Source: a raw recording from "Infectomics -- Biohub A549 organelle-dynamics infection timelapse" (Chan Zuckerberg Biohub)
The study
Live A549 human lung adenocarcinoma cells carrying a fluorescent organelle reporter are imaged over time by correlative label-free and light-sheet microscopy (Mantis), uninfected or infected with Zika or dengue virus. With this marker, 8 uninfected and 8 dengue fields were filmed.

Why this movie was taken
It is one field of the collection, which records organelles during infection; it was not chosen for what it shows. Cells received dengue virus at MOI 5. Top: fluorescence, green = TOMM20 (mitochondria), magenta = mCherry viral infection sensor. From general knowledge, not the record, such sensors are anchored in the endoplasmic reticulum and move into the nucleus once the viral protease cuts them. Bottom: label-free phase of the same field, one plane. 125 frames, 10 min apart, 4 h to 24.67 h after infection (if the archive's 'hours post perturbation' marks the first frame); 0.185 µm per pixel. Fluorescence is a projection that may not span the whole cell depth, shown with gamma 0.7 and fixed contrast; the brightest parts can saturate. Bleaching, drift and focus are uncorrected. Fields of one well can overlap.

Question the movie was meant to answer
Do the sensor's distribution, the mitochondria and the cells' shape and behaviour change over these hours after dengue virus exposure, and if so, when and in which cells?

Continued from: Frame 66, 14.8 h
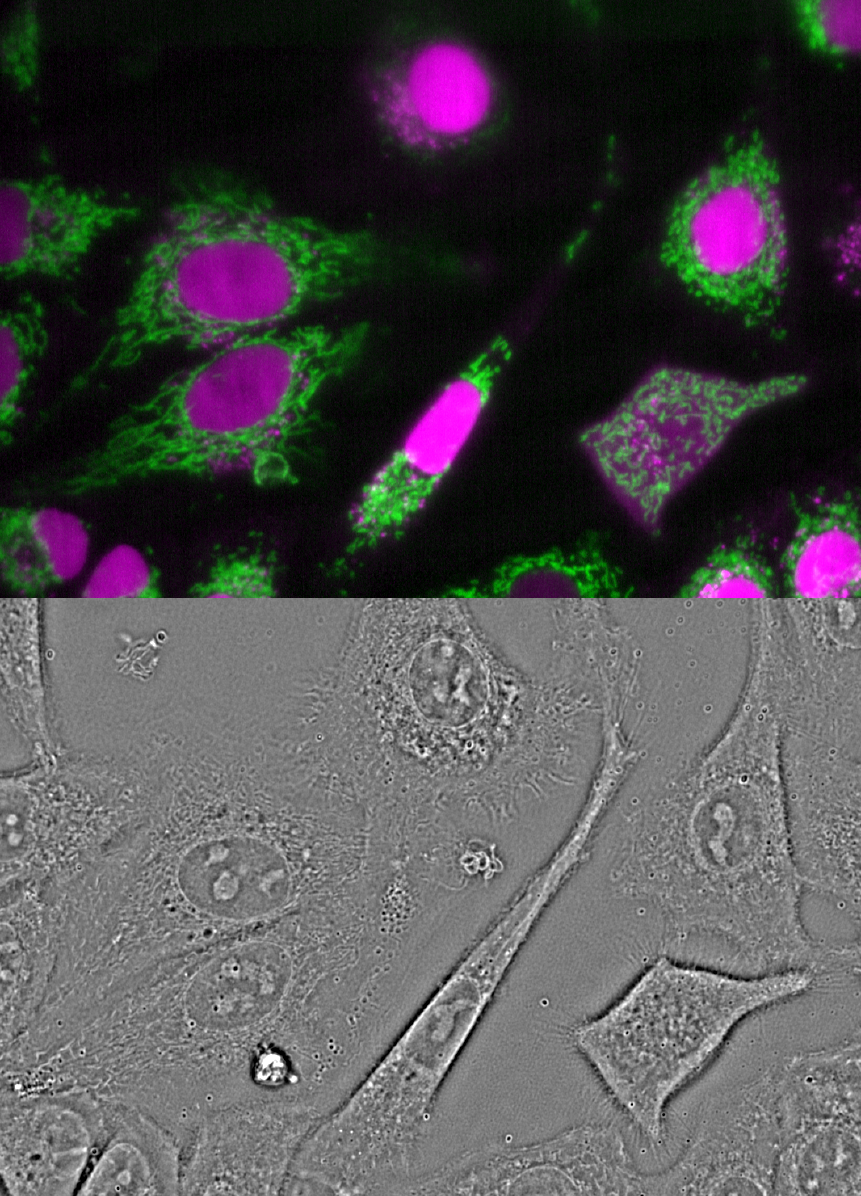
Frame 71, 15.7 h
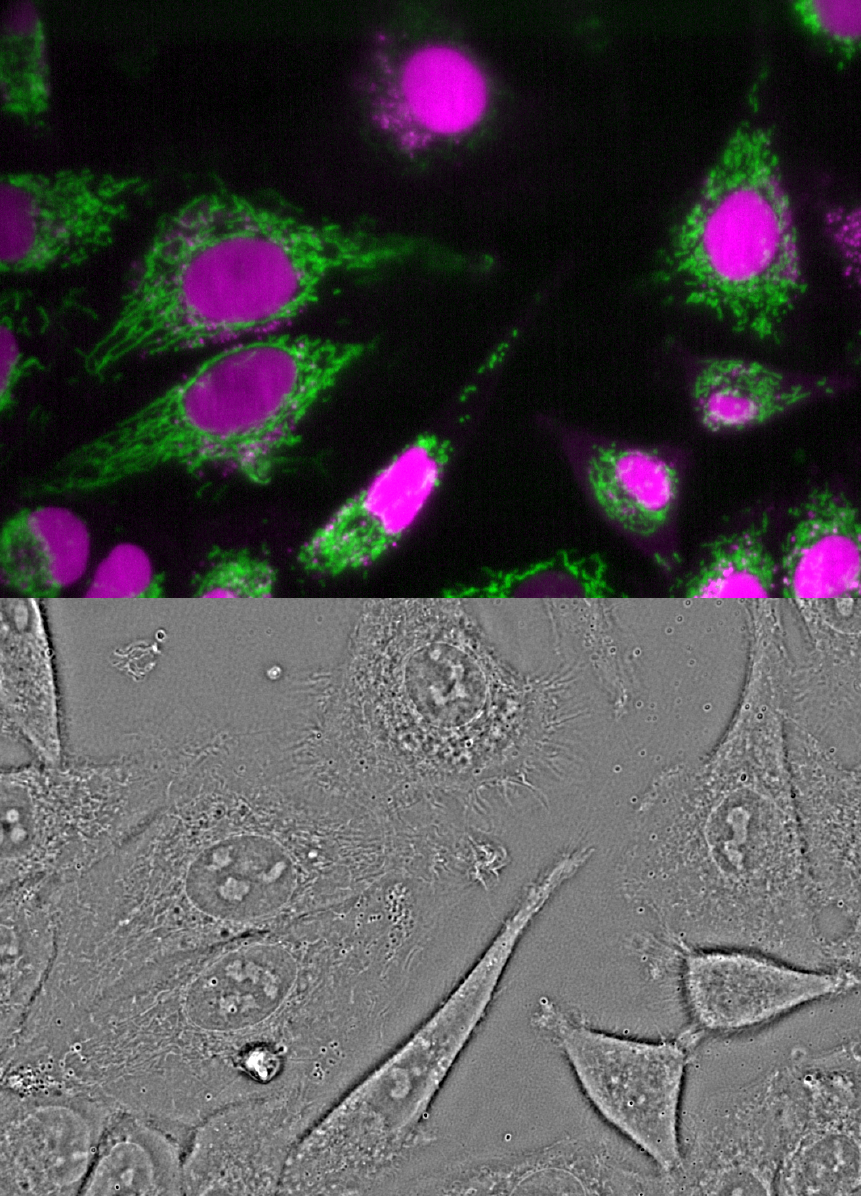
The lower right cell completes mitosis, which rules out the acute injury I had left open. It rounds by 15.2 h with sensor throughout, and by 15.3 h it has cleaved, sharing its mitochondria between both daughters. mCherry concentrates in small nuclei by 15.5 h and brightens by 15.7 h, again fitting re-import of an already soluble pool as nuclear envelopes reform. The short, dispersed mitochondria were therefore probably mitotic fission, well known in other cells, rather than viral damage; they now gather around the daughter nuclei. The daughters respread away from each other, still joined by a thin, probable midbody bridge.

The migrating cell releases its rear: between 15.2 and 15.3 h its tail recoils into a blunt tip, then tapers again, as expected when adhesions give way under tension. Its tail mitochondria come along as short pieces, perhaps compacted by the recoil.

The upper right cell's mitochondrial ring spreads outward again, so the earlier collapse was reversible. Nuclear sensor elsewhere stays roughly level.

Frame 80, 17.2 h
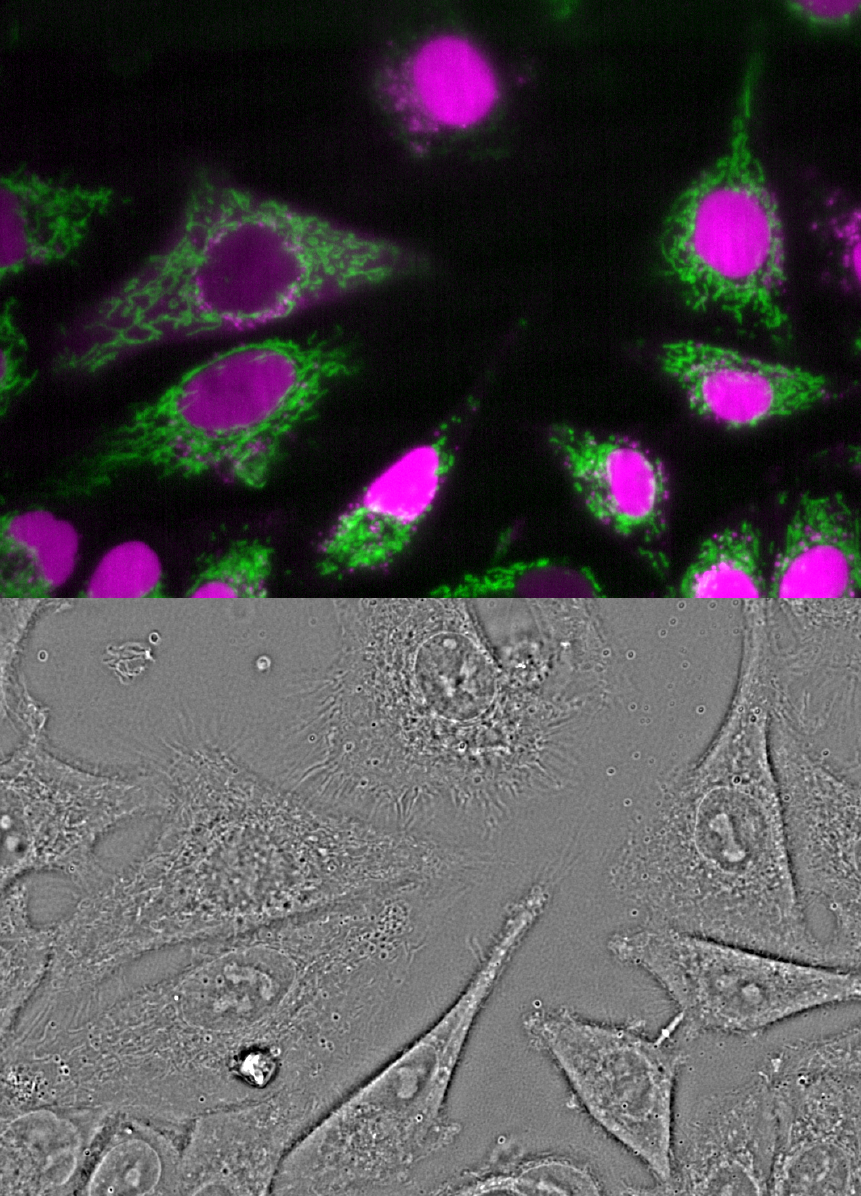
The upper cell of the central pair has probably entered mitosis. Its nucleus still concentrates mCherry at 17.0 h, although the nucleoli are already less distinct. By 17.2 h the sensor has spilled into the cytoplasm, the nuclear outline and nucleoli are lost, and the leading process has drawn in. The abruptness fits nuclear-envelope breakdown freeing a soluble pool, as in the earlier divisions. The mitochondria are shorter but still exclude a central zone, which probably holds the spindle and chromosomes. Rounding and cleavage have not yet occurred.

The lower right daughters keep respreading: their nuclei enlarge and fill with mCherry, while mitochondria extend from the perinuclear region into new processes. A straight, refractile bridge still joins them at 17.2 h, so abscission is probably incomplete.

The migrating cell's tail loses most of its mitochondria, and its front broadens.

Beside the uppermost nucleus, a rounded, granular body appears by 16.7 h. It lies in a notch at the cell's edge rather than among its organelles, so it is more likely a rounded neighbour or dead-cell fragment than a vacuole; that cell's nuclear sensor stays roughly level.

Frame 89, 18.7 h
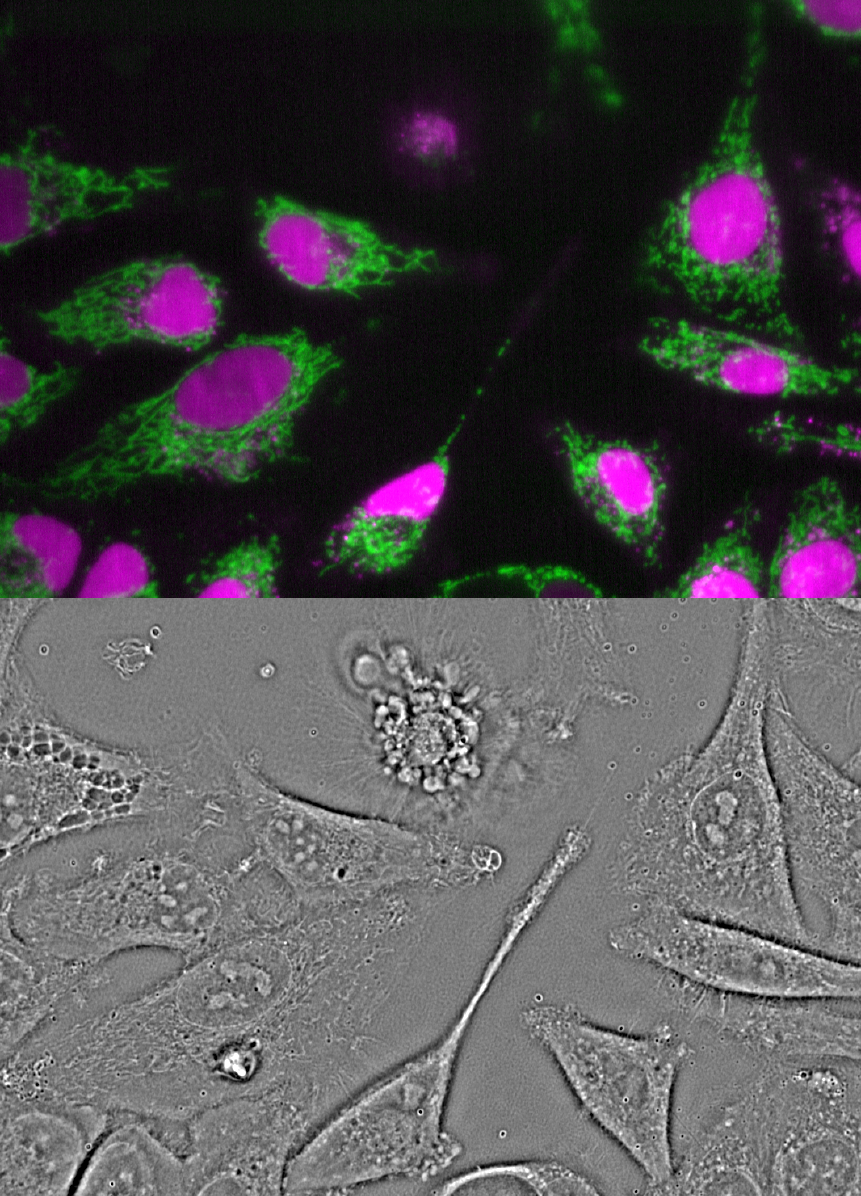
The uppermost cell, the first to shift its sensor strongly, dies. At 18.5 h its body is still spread, its nucleus bright and its nucleoli distinct; ten minutes later it has shrunk into a cluster of blebs and lost most of its nuclear mCherry. Blebbing suggests apoptosis, and the sensor loss probably means leakage through ruptured membranes, although lifting out of focus could contribute. Infection is a plausible cause, unproven from one cell.

The upper cell of the central pair confirms mitosis: it rounds by 17.7 h and has cleaved by 17.8 h. Both daughters then concentrate mCherry in their nuclei and respread with tubular mitochondria. Their smaller nuclei look brighter than the mother's, which re-import into less volume could explain without new cleavage.

The left-edge cell fills with large vacuoles from about 18.2 h while its mitochondria stay tubular. Swollen endolysosomes, macropinosomes or ER are possible sources.

The lower right daughters' bridge shortens from 17.3 h and is broken by 17.7 h, consistent with abscission.

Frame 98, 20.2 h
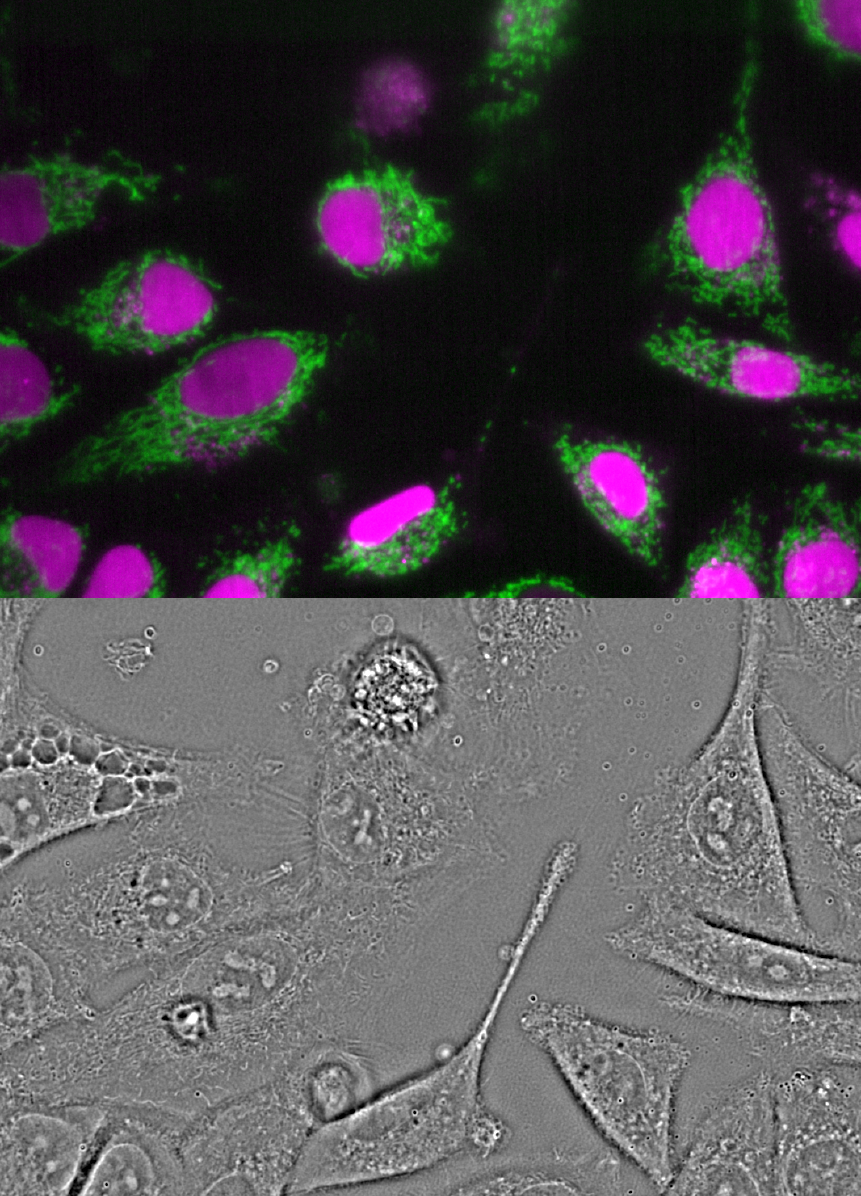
The uppermost cell's death runs to completion. Its blebs scatter around it until about 19.3 h, then the remains contract into a compact granular body by 20.0 h with only diffuse mCherry left, as expected of a late apoptotic corpse losing membrane integrity. A rounded vesicle with faint TOMM20 settles at 19.3 h against the migrating cell, which now lies in the lower centre, and then dims; it is perhaps an apoptotic body from that corpse, though its origin was not captured.

The right daughter of the central division pushes out a mitochondria-filled process by 19.0 h, withdraws it by 19.7 h and spreads broadly, its nucleus rounding. The process was therefore exploratory, and post-mitotic respreading continues beside the corpse.

In the migrating cell, called the lower central cell from here, the nucleus flattens into a rod along one cell edge while mitochondria largely leave its long process, as if tension along the cell compresses it. Its mCherry was already at the top of the recorded range, so no further gain can be read.

In the left-edge cell, vacuoles become fewer and larger, suggesting fusion, while mitochondria remain tubular. Nuclear sensor elsewhere stays roughly level.

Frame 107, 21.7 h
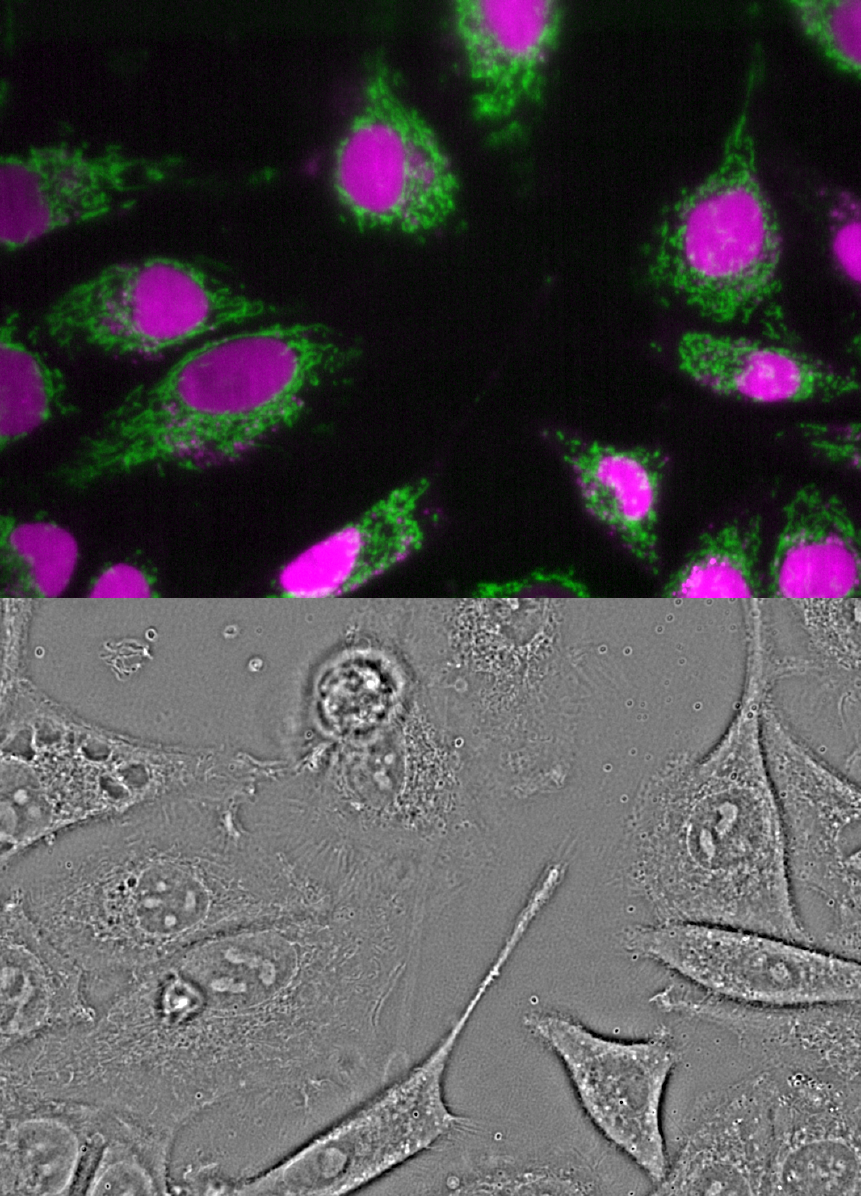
The left-edge cell resolves much of its vacuolation without dying. Its large, sharply outlined vacuoles shrink and flatten into irregular remnants from about 21.2 h, while its nuclear sensor is retained and tubular mitochondria extend further forward. This reversibility fits endolysosomes or macropinosomes shedding fluid or fusing away, and argues against a terminal, death-linked swelling.

The corpse loses its diffuse mCherry from 21.3 h just as it drifts out of focus, so it has probably lifted above the imaged depth; further leakage is possible. The right central daughter moves against it and extends mitochondria that way. Epithelial cells can engulf corpses, but contact alone does not show uptake.

The lower central cell moves its nucleus away from its long process, and the nucleus changes from rod to plumper oval. The process thins like a trailing tail, while shorter mitochondria fill the space behind the nucleus.

The left of the two lower right daughters contracts concavely, its nucleus becoming irregular beneath mitochondria, perhaps under tension or from early damage. Another sensor-rich nucleus enters beside the corpse from about 20.7 h; other nuclear signals stay roughly level.

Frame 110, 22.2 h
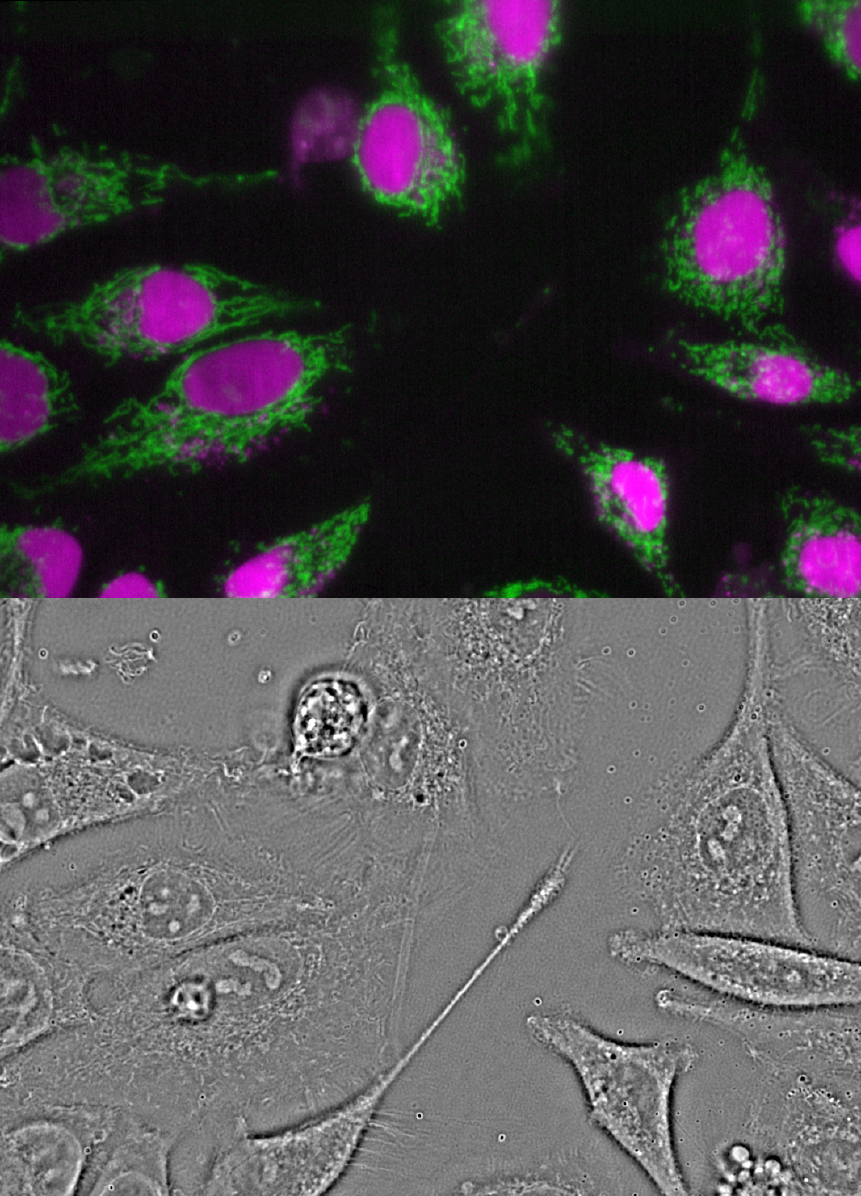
A second cell dies, with the same signature as the uppermost cell. At the lower right edge, the left of the two probable daughters from the 10.5-10.8 h division still holds a bright nucleus with puncta around it at 21.8 h. By 22.0 h it has lost the concentrated nuclear mCherry and most of its TOMM20 signal, and by 22.2 h it is a cluster of round blebs with faint diffuse sensor. Such abrupt collapse suggests apoptosis with leaking membranes, though detachment would also dim it. Its neighbour stays spread, and many sensor-rich cells survive, so nuclear sensor alone does not predict when a cell dies.

The older corpse shows diffuse mCherry again as it shifts away from the central daughter, so its fading was movement out of the imaged depth; it is not engulfed.

The lower central cell moves on, leaving retraction fibres at its side and a longer, thinner tail.

The left lower right daughter's nucleus becomes a smoother oval, favouring reversible tension or overlying mitochondria over early damage.

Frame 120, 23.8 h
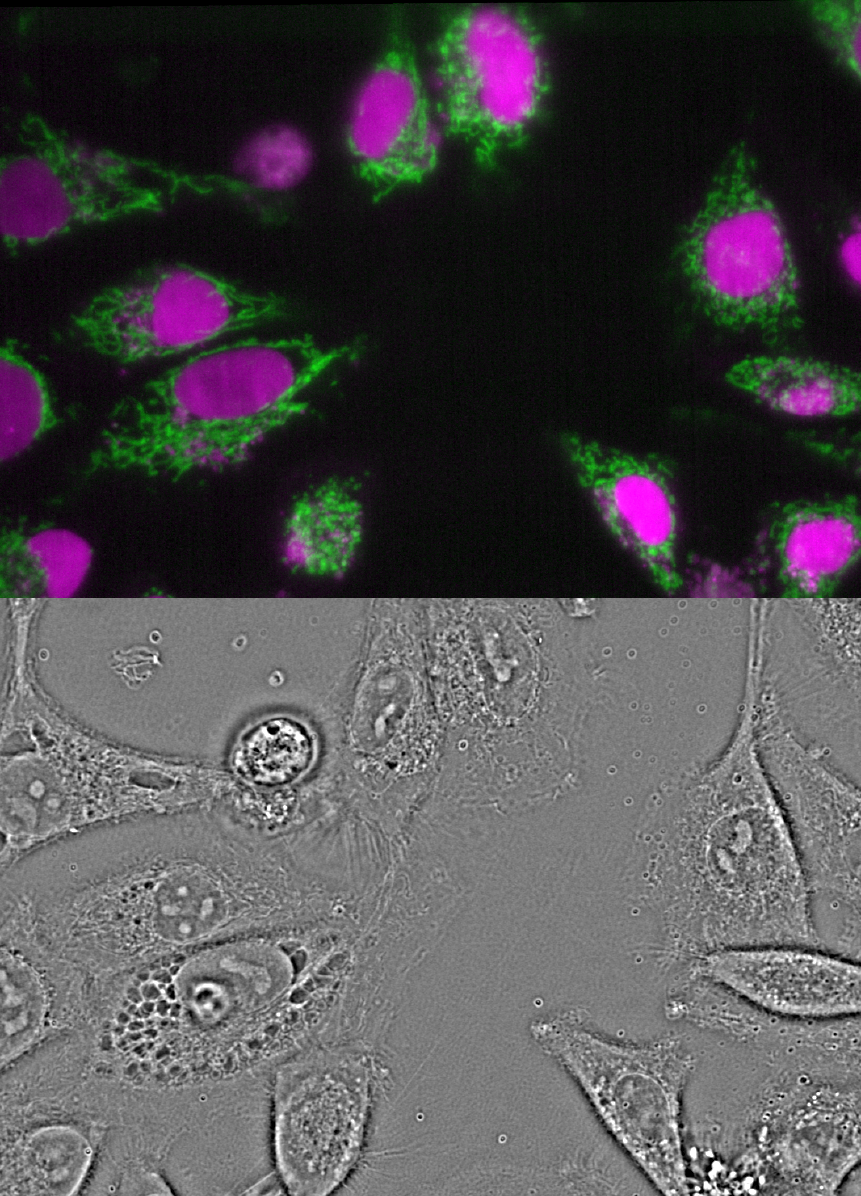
The lower central cell retracts its long process, and its nuclear sensor then disappears from view. The process recoils between 22.5 and 22.7 h, as expected when adhesions release under tension, and the cell shortens into a compact oval. Its nucleus is still bright at 23.0 h, narrows at 23.2 h, and by 23.3 h only a small mCherry patch remains at the edge of a mass of punctate mitochondria. Earlier divisions flooded the rounding cell with sensor; here the cytoplasmic haze rises only slightly, the cell stays oval and no cleavage follows by 23.8 h, so mitosis is unlikely. The nucleus may have tilted out of the imaged depth as the cell shortened and thickened, or soluble sensor may have leaked. The cell has not blebbed and keeps its TOMM20, so death is not evident.

The lower cell of the central pair fills with vacuoles, which first appear beside the nucleus at about 22.5 h, are clear from 23.0 h and enlarge into a honeycomb around it. The refractile fragment that had ridden on this cell now looks rounded and indents the nucleus, so it may have been engulfed; whether that is linked to the vacuoles is unknown. Flaviviruses can induce ER-derived vacuoles, but swollen endolysosomes or macropinosomes remain possible. Nuclear sensor and tubular mitochondria persist, as in the left-edge cell, so vacuolation need not mean imminent death.

